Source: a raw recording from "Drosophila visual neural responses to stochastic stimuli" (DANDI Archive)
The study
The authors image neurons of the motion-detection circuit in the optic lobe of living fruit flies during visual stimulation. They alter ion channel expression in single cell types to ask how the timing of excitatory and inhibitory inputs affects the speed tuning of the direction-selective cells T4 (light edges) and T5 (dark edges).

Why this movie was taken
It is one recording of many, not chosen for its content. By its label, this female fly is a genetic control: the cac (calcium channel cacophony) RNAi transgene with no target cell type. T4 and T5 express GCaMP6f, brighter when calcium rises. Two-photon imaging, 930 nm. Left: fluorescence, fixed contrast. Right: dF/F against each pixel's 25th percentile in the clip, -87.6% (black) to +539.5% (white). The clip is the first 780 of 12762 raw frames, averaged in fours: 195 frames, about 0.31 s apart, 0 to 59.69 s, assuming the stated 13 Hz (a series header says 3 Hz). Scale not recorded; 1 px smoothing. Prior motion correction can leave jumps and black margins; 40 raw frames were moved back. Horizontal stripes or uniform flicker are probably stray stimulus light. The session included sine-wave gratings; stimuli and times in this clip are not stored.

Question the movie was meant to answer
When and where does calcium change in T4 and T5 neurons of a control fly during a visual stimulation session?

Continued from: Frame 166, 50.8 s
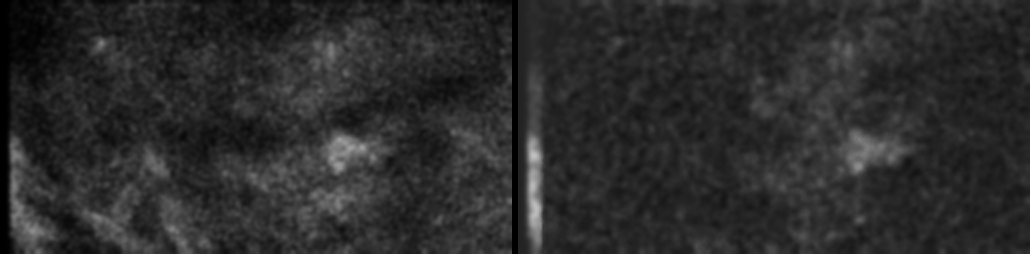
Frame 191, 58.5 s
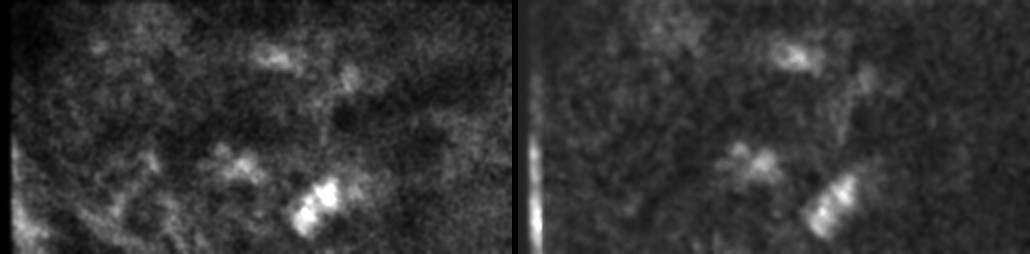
T4 and T5 finish one response, rest for about two seconds, then build toward one of the strongest and most distributed responses so far. The strip cluster is still compact and bright until 52.6 s but nearly gone by 53.2 s, as expected once drive ends and calcium is cleared.

By 54.8 s the neurites are near rest. A lower-band group farther from the strip rises weakly at 56.0 s, joined at 57.2 s by a diffuse upper-band stretch. By 58.5 s the lower group is a strong, elongated cluster, with a second cluster nearer the loop and separate upper-band foci. These are the groups that opened the first episode at about 9-10 s, and other control flies also respond again at about 57 s. The same stimulus has probably returned and driven the same retinotopic columns; chance or spontaneous activity would not readily recreate this pattern.

The margin holds steady and the fork stays recognisable, so calcium entry explains the rises better than slip, although depth may sharpen some sites. A thin active process runs from an upper patch into the strip, modestly reviving the idea of neurites linking the bands, but it cannot be traced across.

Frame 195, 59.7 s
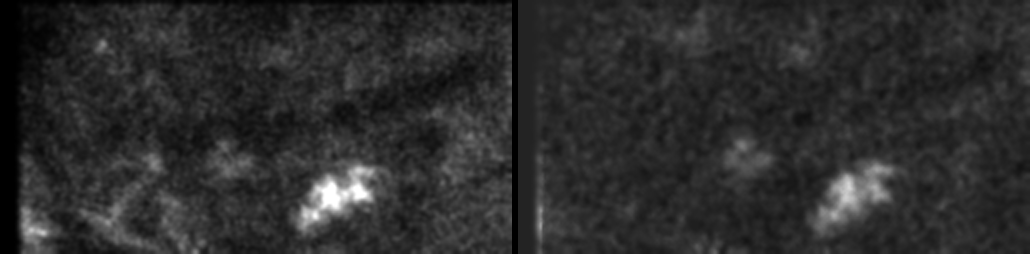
T4 and T5 drive ends across the upper band and narrows to one stretch of the lower band, where it passes to neighbouring neurites as the clip closes. The upper-band foci fade over about a second. The lower cluster nearer the loop strengthens until 58.8-59.1 s and then fades to a faint trace, so it peaked later than they did. This staggered, gradual loss suits channel closure and calcium clearance at sites whose drive ended at different times.

The elongated cluster dims until 59.4 s, but its far stretch, faint at 58.5 s, is strong by 59.7 s as the cluster brightens again. New calcium entry as drive reaches adjacent columns probably explains this. The lower band followed the same order at 10-11 s: the cluster nearer the loop faded while the elongated one grew outward. Both the places and their sequence recur about 49 s later, the strongest sign that a repeated stimulus drives these neurites.

The margin widens from 59.4 s, so a depth change may contribute, although the loop keeps its place and the other sites keep fading. The thin process disappears by 58.8 s as the loop blurs, so it may simply have left focus and is weak evidence for a link between the bands.

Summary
T4 and T5 neurons compute motion direction by comparing excitation and inhibition from neighbouring points in visual space, as known from other work. Preferred motion depolarises them and opens calcium channels, and GCaMP6f reports the calcium that enters. Here a weak widespread rise faded by about 4 s and the neurites rested until about 8 s. They then became active in recurring episodes, mostly in small groups. Several sites rose together at 8.3-11 s. Activity then swept from the margin outward along both bands at 11.4-15 s, and took much the same route again at 23.4-25.8 s. At 33.8-36 s, during the broadest response, and again at 44.9-48 s it passed the other way, toward the margin. Slower, local activity filled the intervals: 17.5-23 s, 28-33 s, 36-43 s and, beside the strip, 46.8-52.6 s. From 56-57 s the sites of 8.3-11 s lit up again in a similar order. Groups that switched off often lost about half their signal every 0.3-0.4 s, as expected from calcium clearance and GCaMP6f.

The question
The movie answers this largely. Calcium rises in local groups of T4/T5 neurites on both sides of the dim strip while most neuropil changes less, and its timing is set by the stimulus programme. Three other control flies become active at similar times (about 8-14, 24-26, 33-37, 45-48 and from 57 s; mean correlation between flies about 0.6), and each repeats its first response after about 49 s. The best evidence for calcium is that repeat, together with neighbouring groups rising and falling oppositely in steady tissue, as at 13.2-13.8 and 34.8-35.1 s. Which stimulus each episode belongs to is not stored; T4, T5, dendrites and terminals cannot be separated. The uncertain frame rate limits absolute timing, and control flies alone cannot show an RNAi effect.

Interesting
The order of activation reverses. Sites are visited in one order at 11-15 and 23-26 s and in the opposite order at 33-36 and 45-48 s, and this also holds in three other control flies. A pattern crossing the retinotopic map in one direction and later in the other would explain it. I am fairly sure of the reversal and moderately sure of the cause. The stimulus log, or receptive fields mapped at each site, would test it.

The tissue, dim parts included, looks slightly brighter between the sweeps at about 14-24 and 36-45 s than at 28-32 or 53-57 s; two other control flies show this much more clearly, by a similar amount in dim and bright tissue, as stray screen light would. The episodes at 8-13, 33-36 and 57 s might then be light edges driving T4, and those near 25 and 46-50 s dark edges driving T5. Confidence is low; single light and dark edges with logged times would test it.

Some groups outlast GCaMP6f decay (lower band to 41.2 s; strip group 46.8-52.6 s), suggesting repeated or sustained calcium entry, perhaps from a slow pattern lingering over their receptive fields. Confidence is moderate, given depth changes. The jumps in view at 24.9, 33.8 and 37.2 s are probably faults of the earlier motion correction: similar jumps occur in two other flies at other times, so they say nothing firm about behaviour.

